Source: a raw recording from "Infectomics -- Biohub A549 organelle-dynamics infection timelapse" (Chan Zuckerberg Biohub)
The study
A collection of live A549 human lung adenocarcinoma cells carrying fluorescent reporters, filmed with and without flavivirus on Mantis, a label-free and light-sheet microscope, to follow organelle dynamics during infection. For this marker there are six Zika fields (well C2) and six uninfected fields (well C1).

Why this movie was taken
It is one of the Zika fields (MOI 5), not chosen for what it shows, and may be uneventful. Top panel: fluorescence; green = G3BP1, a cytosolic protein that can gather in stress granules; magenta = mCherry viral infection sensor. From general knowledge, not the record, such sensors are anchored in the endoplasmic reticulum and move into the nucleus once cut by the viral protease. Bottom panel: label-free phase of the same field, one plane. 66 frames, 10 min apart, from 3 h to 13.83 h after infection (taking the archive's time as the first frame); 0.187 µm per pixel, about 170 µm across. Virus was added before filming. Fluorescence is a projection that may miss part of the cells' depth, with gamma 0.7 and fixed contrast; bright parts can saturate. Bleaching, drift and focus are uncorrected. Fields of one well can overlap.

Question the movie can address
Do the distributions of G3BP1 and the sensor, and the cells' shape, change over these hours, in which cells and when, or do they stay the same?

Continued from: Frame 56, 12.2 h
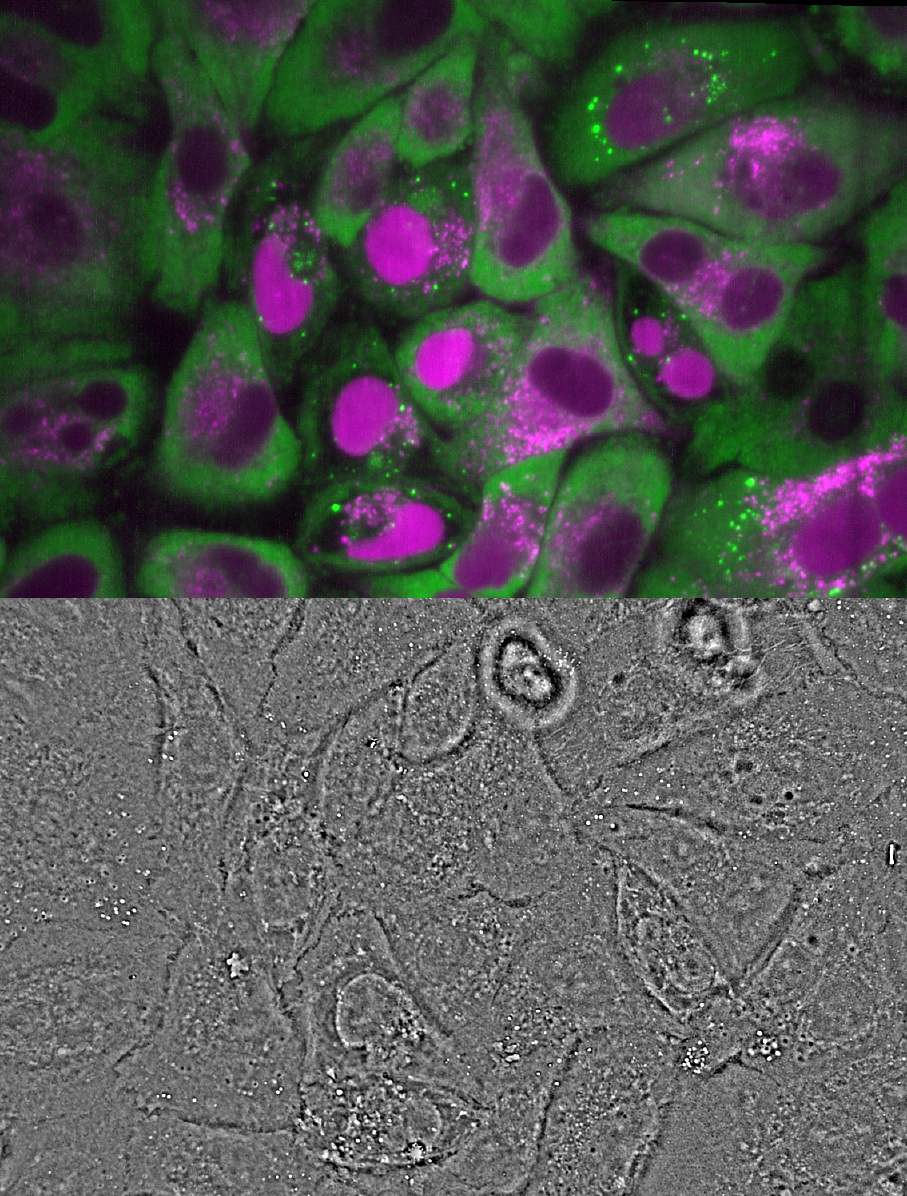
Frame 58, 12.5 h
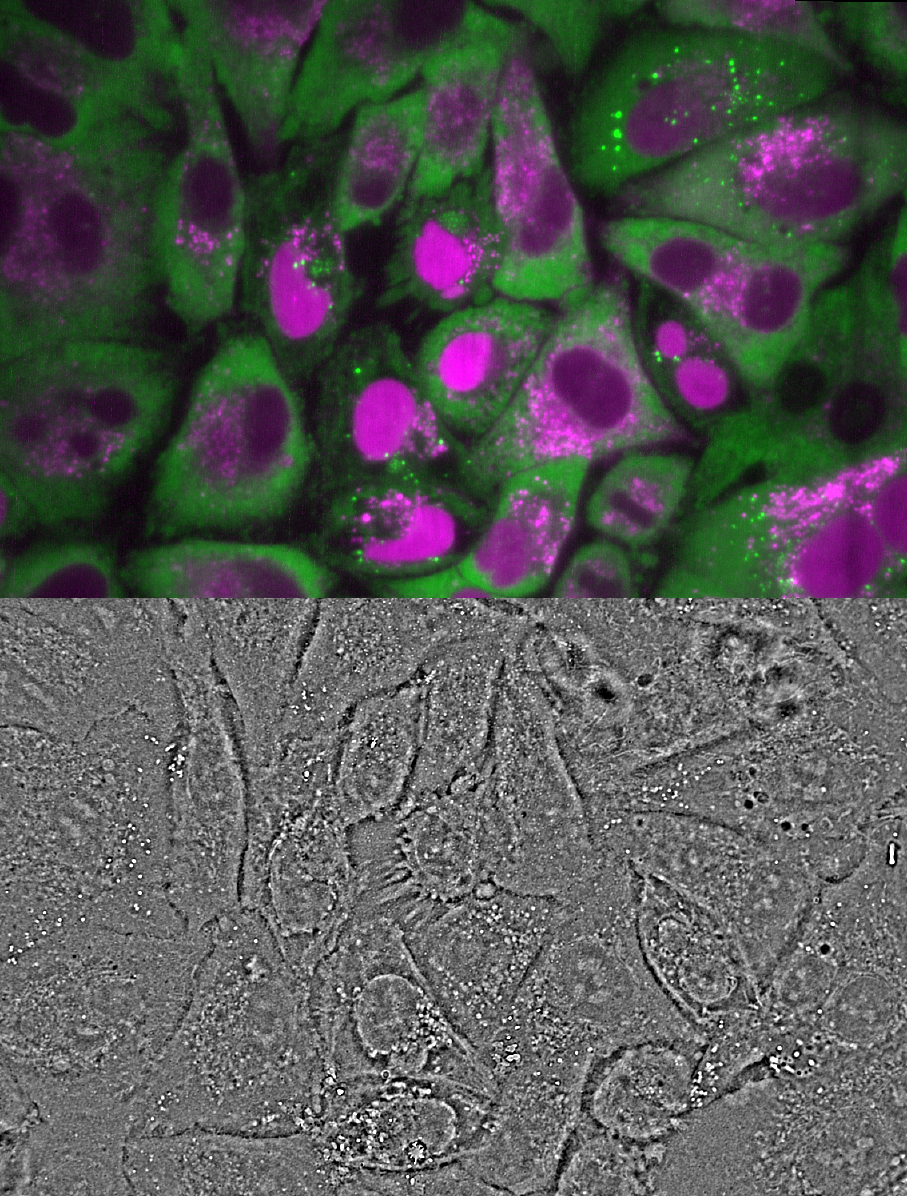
One strongly mCherry-positive A549 cell, the puncta-rich daughter that recovered earlier, contracts again. At 12.3 h it is still spread with a smooth, round nucleus; by 12.5 h it has pulled inward, phase shows a spiky edge tethered by retraction fibres, and a gap opens beside the tall cell. Its nucleus becomes smaller in outline and angular, with a small mCherry-filled lobe below. Loss of the adhesion tension that flattens nuclei could explain this, although early death is possible. The bright nuclear mCherry argues against lysis, and the earlier recovery means this retraction need not be final.

A cell below and to the right of the centre, with little nuclear mCherry, divides. By 12.3 h it has rounded and G3BP1 surrounds an irregular dark chromosome band, fitting prometaphase or metaphase; by 12.5 h two adjoining daughters are in telophase, each with a compact chromatin bar and sensor puncta around it. Division thus continues among cells with little reported protease.

The upper-right and lower-right cells keep their stress granules.

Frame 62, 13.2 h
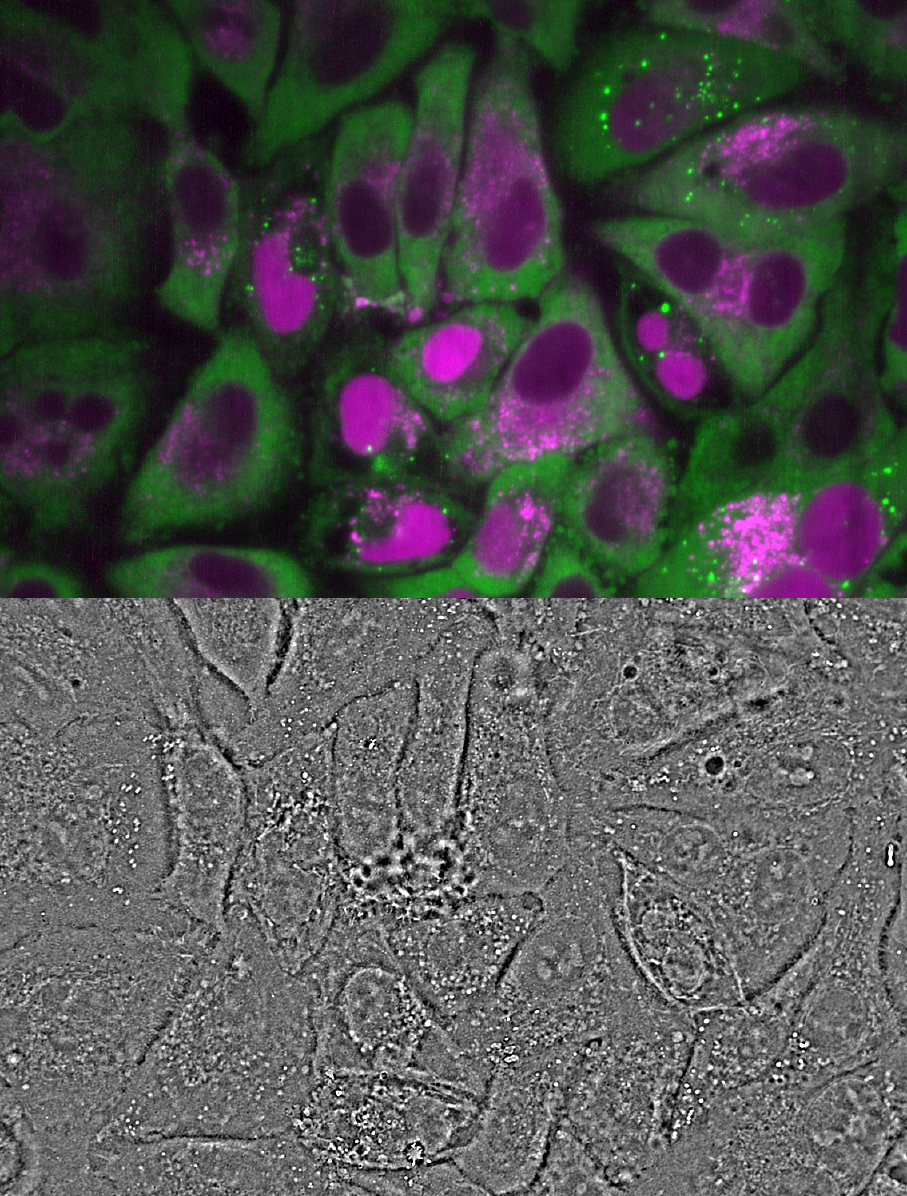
The contracted, mCherry-bright cell now dies, so its second retraction proves terminal. By 12.7 h its round nucleus is lost and its body is coarsely blebbed. By 12.8 h it has broken into separate bodies, many still filled with mCherry and a few with G3BP1, and by 13.2 h few remain. Retention of soluble protein in discrete bodies favours apoptosis over primary lysis. It is the second mCherry-positive cell seen to die, though viral causation remains unproven. The two recent daughters above lengthen into the vacated space; whether they engulf debris is unclear.

The two telophase cells re-form one dim, G3BP1-free nucleus each by 12.7 h. Both bleb, as cells often do when they regain adhesion after division, then start respreading.

The small daughter beside the lower-edge cell now has clear nuclear mCherry, about twice its level at 11.5 h, so cleavage is reported in a new cell within about two hours of division.

A third cell, below the upper-right one, gains small G3BP1 foci from 12.7–12.8 h despite little nuclear mCherry, so granules may precede detectable cleavage or arise independently of it.

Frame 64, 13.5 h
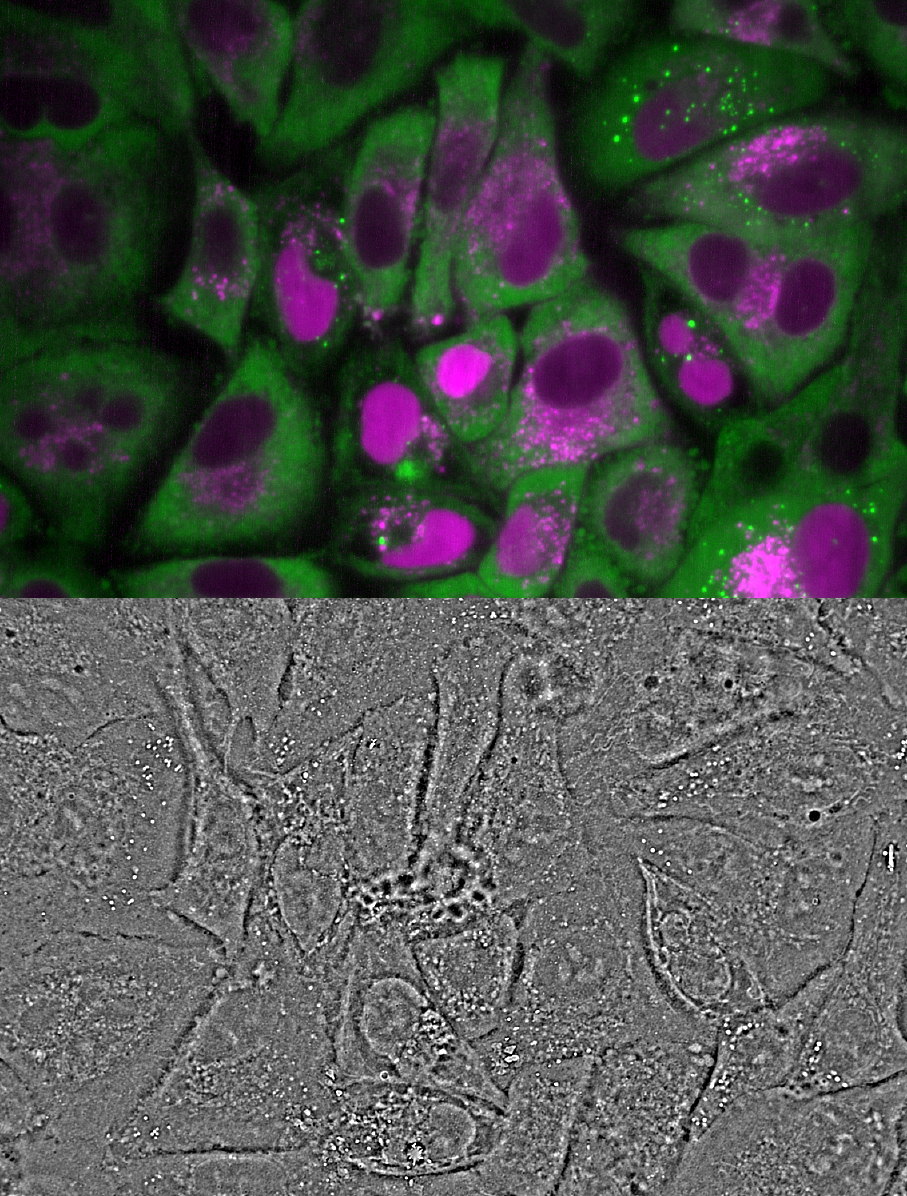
Another A549 cell reporting strong protease activity contracts. The small mCherry-bright cell below the recent death still reaches toward its right neighbour at 13.2 h. By 13.5 h it has drawn in that extension and become a compact polygon, with dark gaps opening at its borders. Its nucleus becomes smaller in outline and its mCherry brighter. The same nucleus was equally compact and at least as bright near 12.7–13.0 h, then larger and dimmer at 13.2 h, so flattening and rounding of the nucleus, which dilute and concentrate the same protein, probably explain much of the change. The dead cell started similarly, but this one keeps abundant cytosolic G3BP1, an intact nucleus and no coarse blebbing, so it may recover.

In the neighbouring mCherry-bright cell, a hazy G3BP1 patch beside the puncta grows and phase shows coarse vesicles there. It lacks the sharp outline of a stress granule and could be cytosol trapped between organelles or a protein assembly.

The elongated daughter above shifts its nucleus away from the remaining debris while its tail stays there; uptake is still unproven. Established stress granules and the lobed cell's intact, mCherry-filled nucleus persist.

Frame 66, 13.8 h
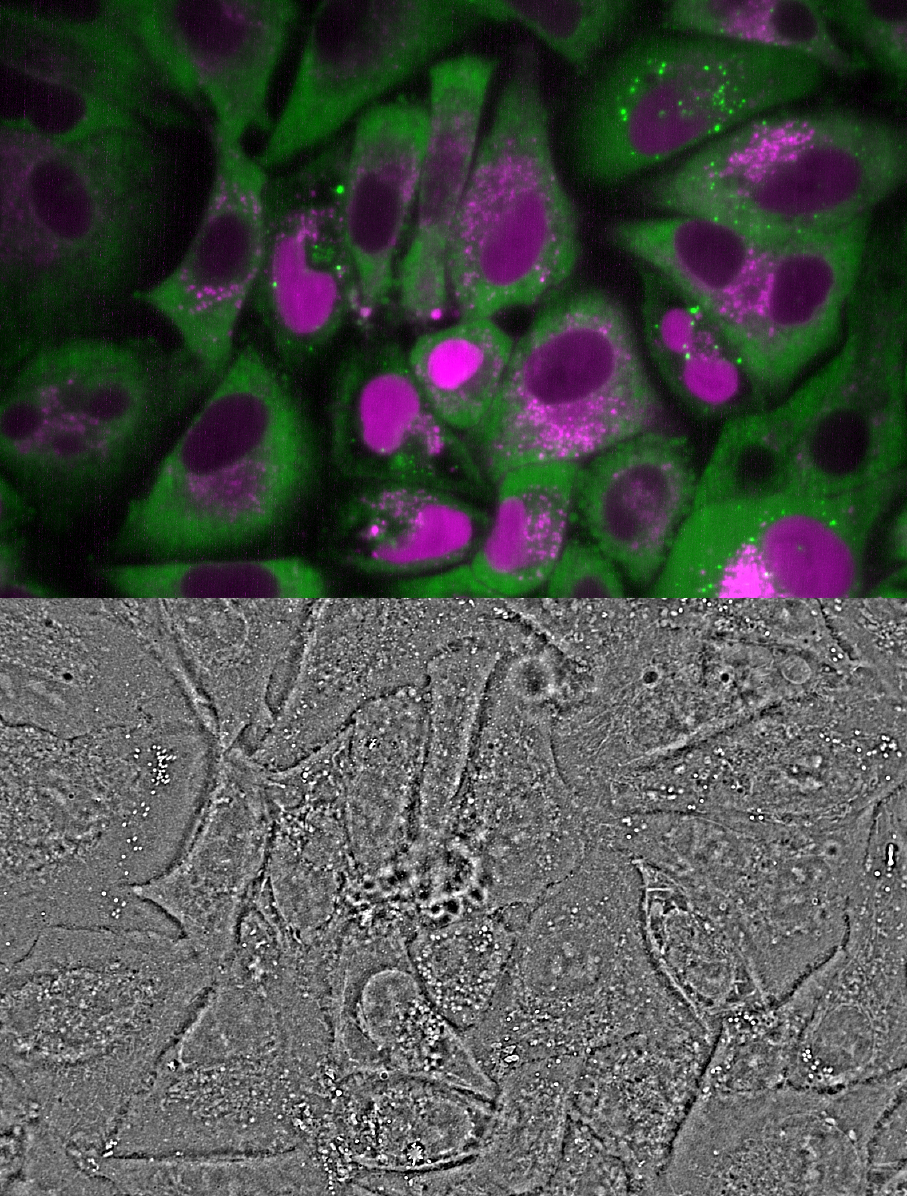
The hazy G3BP1 patch in the mCherry-bright cell beside the contracted one disperses, fading by 13.7 h and leaving faint specks at 13.8 h. Such rapid loss argues against a stable aggregate and fits a reversible assembly or cytosol pooled between moving organelles. The lower-edge cell also loses its few G3BP1 foci, while the tall cell's notch keeps its haze and one peripheral focus brightens. In these strongly mCherry-positive cells, G3BP1 assemblies are therefore small and changeable, whereas the upper-right cell's granules persist. In the lower-right cell, foci are now small and few, G3BP1 is again mostly diffuse and nuclear mCherry is higher than when its granules formed, so that response is waning.

The contracted cell stays compact with an intact, bright nucleus and no coarse blebs, so its fate is open when recording ends. The small daughter to the right of the lower-edge cell keeps the nuclear mCherry it gained earlier; its nucleus now narrows and shifts away from its puncta, so compaction alone could account for any further brightening.

Over the movie, reported protease activity appears asynchronously, granules assemble in few cells, and two mCherry-positive cells die. Uninfected fields show no comparable granules or spread of bright nuclei, so both responses go with Zika exposure, but the deaths are too few to assign.

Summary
In these A549 cells, cytosolic G3BP1 follows the stress response, and nuclear mCherry probably reports sensor cleavage by the Zika protease. From 3 to about 5.5 h, the cells close a gap by ruffling and spreading, some bleb reversibly and several divide, while G3BP1 stays diffuse and nuclei stay dim. From about 5.8 h, scattered cells accumulate smooth nuclear mCherry, each at its own time and over hours. One such cell divides at about 7.5–7.8 h, and both daughters regain the signal. The upper-right cell assembles stress granules at 8.0 h, a lower-right edge cell by 8.2 h and a lower-right cell by 11.7 h; none has a strongly mCherry-bright nucleus when they form. Many strongly positive cells later retract, thin, lose diffuse G3BP1 or develop indented or lobed nuclei. Retraction reverses in one daughter by 10.8 h, but the same cell dies from 12.7 h. Another positive cell dies near 9.0 h, and a dim one by 11.2 h. Dim cells keep dividing.

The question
The movie answers partly. It clearly shows that the distributions and shapes change, in which cells and when. Nuclear mCherry is uniformly low at 3.0 and 5.0 h, bright in a subset by 7.8 h and still uneven at 13.8 h. G3BP1 is diffuse through 7.8 h. Persistent granules mark the upper-right cell from 8.0 h, while bright cells hold smaller, changeable foci. In three uninfected fields the typical nucleus does not brighten, bright nuclei are confined to a few cells rich in sensor throughout, and no comparable granules build up, whereas a second Zika field shows both changes. The two responses therefore go with Zika exposure, although these are one infected and one uninfected well. Blebbing, gap closure, rounding and division also occur uninfected, so those shape changes are not specific. Clear break-up of cells was not noticed in the uninfected frames sampled, but three deaths here are too few to blame the virus. Clock times carry a doubt: one cell of the pair respreading at 3.0 h divides at 11.8 h, and mitoses pass in two or three frames, so intervals may be longer than labelled.

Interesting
1. Between 7.8 and 12.2 h diffuse G3BP1 falls by roughly a quarter to nearly a half in several mCherry-positive cells and by about a fifth or less in most dim neighbours, which argues against bleaching alone. The cell with the brightest nucleus is an exception and keeps most of its G3BP1. It could mean reduced synthesis, degradation, recruitment or simply thinner cells; the cause is open. Compare summed G3BP1 with an inert cytosolic marker, and measure translation by puromycin labelling.

2. Nuclei of bright cells curve around puncta-rich regions, and one becomes two-lobed. Zika replication vesicles can cluster on one side of the nucleus in A549 cells (PMC13288479) and might press on it. Moderately sure of an association, since dim and uninfected cells also have irregular nuclei; stain dsRNA, NS3 and lamin, and score nuclei blind.

3. In the upper-right cell, nuclear mCherry more than doubles from 6.2 to 8.3 h, granules appear at 8.0 h, and the signal then levels off, while strongly positive cells continue to rise for at least another hour. A strong stress response may restrict infection, or precede viral suppression of granules. This is tentative: its level overlaps uninfected nuclei, and the later lower-right cell still gains nuclear mCherry as its granules shrink. Track every cell's granules and mCherry across all twelve fields, challenge bright cells with arsenite, and test PKR loss.

